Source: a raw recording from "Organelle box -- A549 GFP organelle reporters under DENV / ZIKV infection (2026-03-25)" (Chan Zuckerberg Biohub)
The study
Live human A549 lung adenocarcinoma cells, each well carrying one GFP-tagged organelle marker (NPM1, H2BC21, ACTB, SLC3A2 or G3BP1), were imaged in 3D every 6 h on a spinning-disk confocal, in two uninfected wells, one Dengue-infected well and one Zika-infected well per marker. The collection pairs organelle reporters with label-free phase across infection.

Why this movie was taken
It is one of 17 uninfected control fields for the G3BP1 marker (stress granules), from well B5; no virus was added. Left panel: GFP-G3BP1, meant to be a maximum projection, but GFP was not recorded in any of the four frames, so this panel is black for lack of data and says nothing about G3BP1. Right panel: one plane of phase reconstructed from brightfield, 0.353 µm per pixel. The 4 frames are at 0, 6, 12 and 18 h after the first. Cells can move, divide or detach unseen between frames; no drift or focus correction was added. Fields of one well may overlap and are not independent replicates. Machine-predicted nucleus and membrane channels are not shown.

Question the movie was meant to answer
Without virus, how do the number, shape and arrangement of the cells in phase compare across 18 h, as a reference for the infected wells?

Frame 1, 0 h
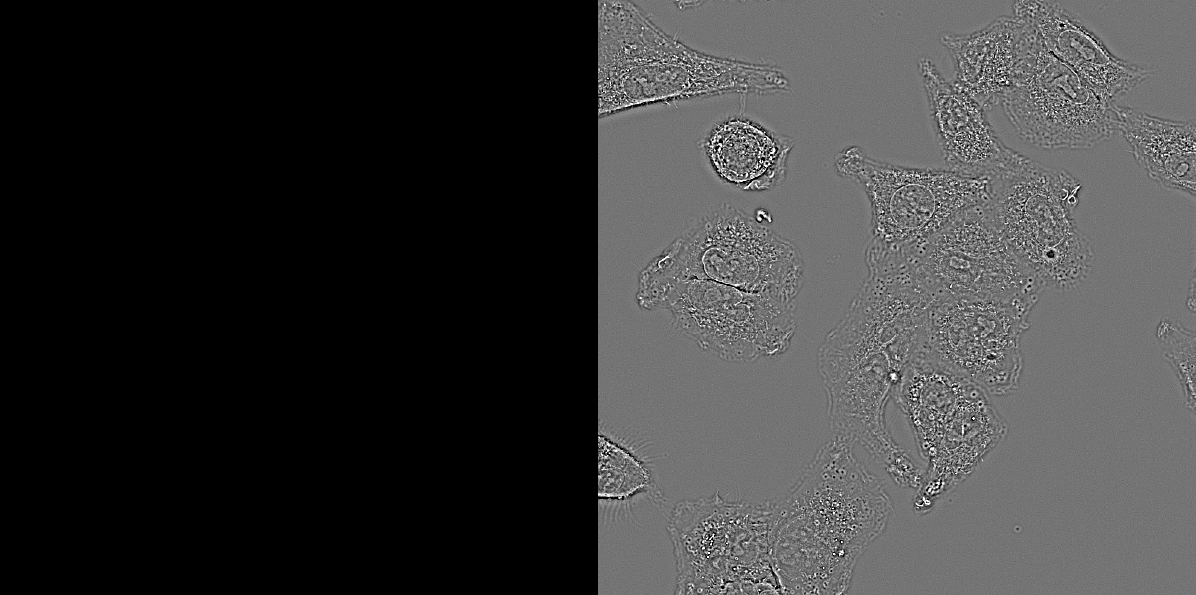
These are A549 cells, an epithelial line from human lung adenocarcinoma, growing without virus. They hold the substrate through integrin adhesions, spread by pushing out actin-driven lamellae, and gather in loose islands as they crawl and divide. In other work, G3BP1 is a cytosolic RNA-binding protein that condenses with stalled mRNAs into stress granules, and flaviviruses can interfere with that response. GFP was not recorded here, so this field can only provide a reference for cell number, shape and arrangement, with phase contrast coming from refractive index.

The population is subconfluent, with roughly twenty whole or partial cells and plenty of open substrate. Most look healthy and well spread, with thin margins, granular cytoplasm, and smooth nuclear outlines enclosing probable nucleoli. A central island joins many cells edge to edge, while two cells to its left press together along a sharp border, perhaps sisters from a recent division. Elongated cells with blunt tips suggest migration, and the fine hairs around one cell at the lower left are probably retraction fibres or filopodia.

One cell has rounded up but keeps a small lamella and a thin strand toward its neighbour. It could be entering mitosis, respreading after division, or losing adhesion; its inner ring resembles an intact nuclear envelope, and no chromosome plate is visible.

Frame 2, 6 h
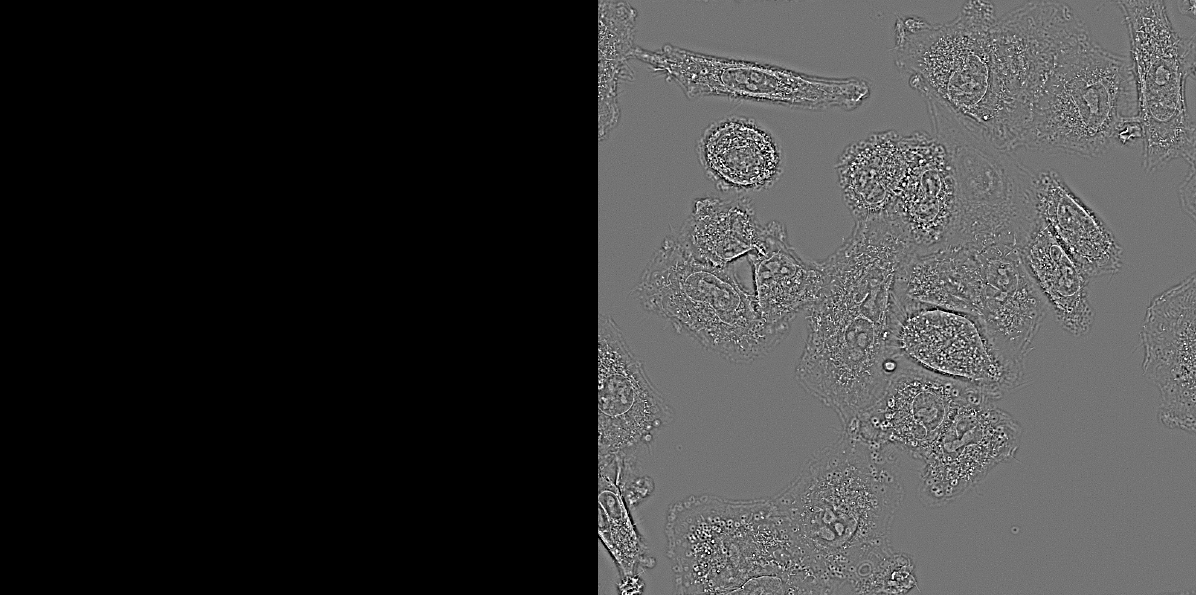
The cells are crawling, trading neighbours and probably dividing, so the islands are enlarging and starting to merge. They now cover about 58% of the ground, up from 47%, and the count has risen from just over twenty to the high twenties. Some of that gain could be migration into the field. At the island's upper end, two compact, granular cells now sit where one broad cell lay, and two slim cells lie side by side at its right edge. Both pairs could be sisters, but no division was caught. The left-hand pair has become a trio around a small gap, and one member now reaches the island.

In the island's centre, one cell has contracted into a thick, sharply bordered body with fine fibres still reaching its surroundings and no nuclear outline. It is probably in mitosis: in another uninfected well, cells with this same sharp rim and uniform interior had G3BP1 throughout, with no dark nucleus, and one held a chromosome plate. No plate is visible here, so simple retraction remains possible.

The isolated round cell has lost its lamella but, if it is the same cell, still shows an inner ring like a nuclear envelope. Mitosis up to anaphase takes A549 cells about half an hour on average in other work (PMC3180452), so poor adhesion now seems likelier.

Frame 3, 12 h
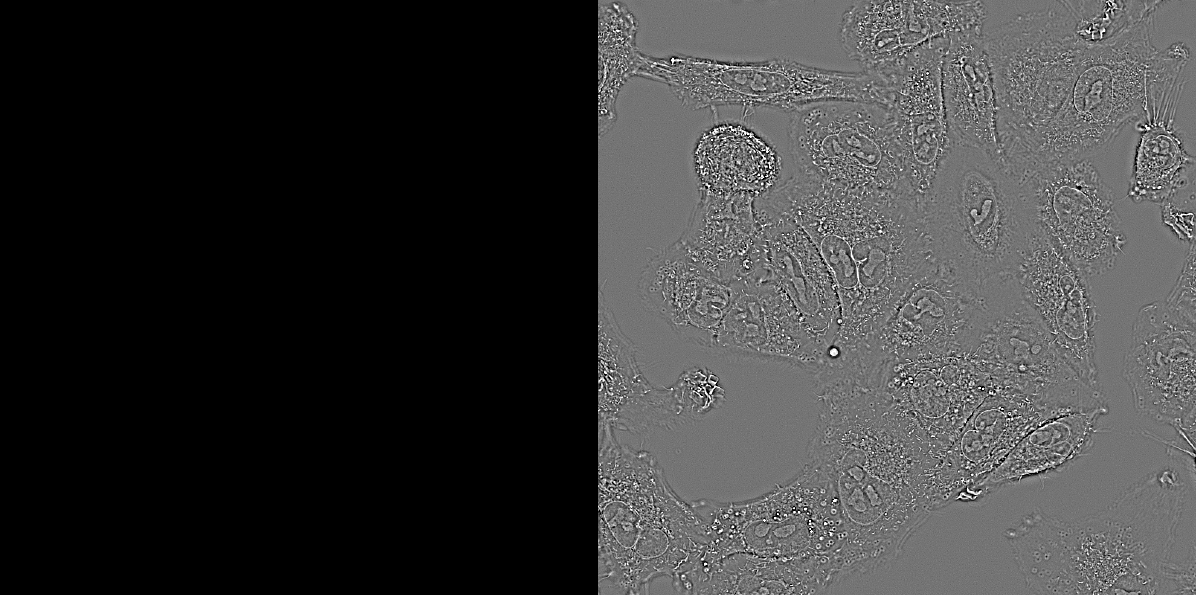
The growing islands have joined into a broader sheet that covers about 72% of the ground. The elongated cell's blunt end now meets the main island, and the trio's gap has closed. Extending lamellae and new cell-cell adhesions probably drive this. The count has risen to just over thirty, with division likely contributing alongside arrivals at the upper and lower right edges.

The thick central cell is gone from its place, where flat cells with clear nuclei and large nucleoli now lie. If it was in mitosis, they may include its daughters, though it could have respread undivided. The compact upper pair has given way to one flat cell and one slim, elongated cell, perhaps the same two after spreading. Two nuclei press together near the centre, so that cell may be binucleate, or two thin cells may overlap. Two nuclei also abutted in that flank of the island at 6 h, so the pairing may be older than this frame.

The isolated cell remains round, now touching the cell below and linked by fibres to the one above. It has widened from about 28 to 32 µm and its inner ring is no longer clear. Twelve hours is far too long for a normal mitosis, but a late mitotic entry cannot be excluded. At the right edge, a compact cell trailing parallel fibres has probably retracted from its earlier footprint.

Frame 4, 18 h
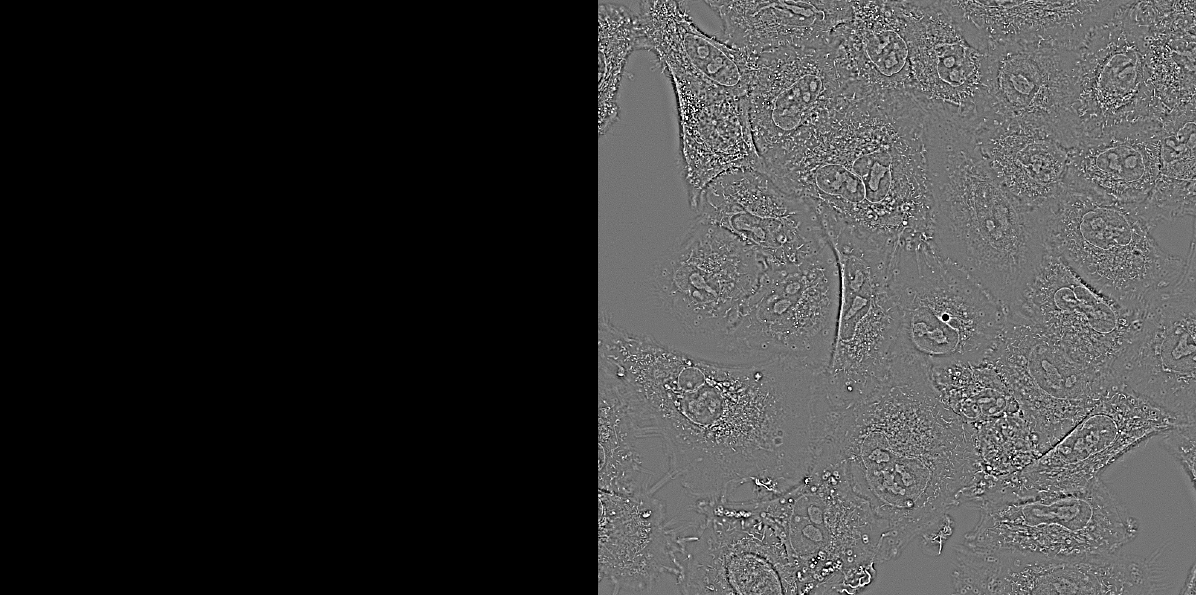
The uninfected cells have become a denser, nearly continuous sheet, with 35 or more whole or partial cells over about 85% of the ground. Since 0 h, covered area has grown about 1.8-fold and cell number about 1.6-fold, so each cell occupies nearly the same area on average and added cells explain most of the filling. Several moderately spread cells with distinct nuclei now occupy the upper right, where broad cells, the fibre-trailing cell and open substrate lay. Division and immigration probably both contribute, although no division was caught. At the lower left, a broad cell has moved its body and two unequal nuclei into the former gap, behind a thin lamella. It may be the cell with a similar unequal pair at the lower edge at 12 h.

The persistent round cell is no longer round. A thick, granular, angular mass lies near its old position, so the cell may have readhered and spread. The mass could instead be part of the elongated neighbour, with no clear border between them, and the round cell may have detached or divided unseen.

The two pressed nuclei have apparently moved together, by nearly 30 µm, within one granular cytoplasm, making a binucleate cell likelier than two overlapping cells.

Without virus, this field fills mainly by gaining cells, with rearrangement. Isolated rounding and binucleation occur here too, so neither alone would indicate infection.

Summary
A549 cells tile a surface by crawling on integrin adhesions, spreading actin-driven lamellae, joining neighbours and dividing. Those mechanisms are known from other work; this movie shows their outcome at four times. At 0 h, just over twenty whole or partial cells formed loose islands over about 47% of the ground. By 6 h (58%), a left-hand pair had become a trio touching the island, compact side-by-side pairs suggested recent divisions, and one thick, sharply rimmed central cell was probably in mitosis. By 12 h (72%), just over thirty cells formed a broader sheet, and flatter cells lay where the thick cell had been. By 18 h, 35 or more cells made a nearly continuous sheet (85%), with gaps mainly along the left and lower edges. A rise of roughly 1.6-fold is close to the 1.7-fold expected from an A549 doubling time near 24 h (PMC7781920), but no division was followed through, and immigration contributes. A round cell persisted to 12 h; its fate by 18 h is unclear.

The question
This movie answers the question partly. Without virus, cell number rose from just over twenty to 35 or more (0 versus 18 h), and isolated islands merged into a near-continuous sheet. Covered area grew about 1.8-fold, so average area per cell changed little and added cells explain most of the filling. Three other uninfected fields, one from this well and two from another, filled similarly, from 56-68% to 89-96%. Shapes stayed varied: most cells were flat with clear nuclei, while some were elongated, thick or round. There was no widespread rounding, detachment or loss of the sheet. Counts are approximate because thin cells overlap and edges cut cells. Six-hour gaps prevent lineage tracing or separating division from migration, and one field cannot represent the well. The missing GFP leaves stress granules untested. Infected wells should be compared at matched times and densities.

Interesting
1. Multinucleation: two pressed nuclei near the centre at 12 h apparently share one cytoplasm at 18 h. Abutting nuclei in the same flank at 0 and 6 h suggest the pair was there from the start, and other cells contain paired or unequal nuclei. Cells with several or lobed nuclei are also common in the other uninfected well, so this belongs to the baseline. Failed cytokinesis, fusion or missegregation are possible. I am fairly confident of binucleation, but not its cause. Membrane and lamin labels with 5-minute imaging would test this.

2. Prolonged rounding: one cell apparently stayed round from 0 to 12 h, far longer than normal mitosis. An inner ring like a nuclear envelope at 0 and 6 h favours interphase rounding, which follows partial loss of adhesion in other cells (PMC10165398); the ring is unclear at 12 h, so late mitotic entry or arrest remains possible. Confidence in long rounding is moderate, as identity is inferred; confidence in respreading is low. Frequent imaging with a histone reporter and annexin V would separate arrest, death and recovery.

3. Clearer nucleoli: nucleoli look larger and smoother at 12 and 18 h than at 0 h. Growth-related ribosome production or flatter nuclei could contribute, but another field of this well shows sharp nucleoli already at 0 h, so uncorrected focus is a likely cause. Confidence is low. NPM1 volumes from focus-matched 3D stacks, with nascent rRNA labelling, would test this.

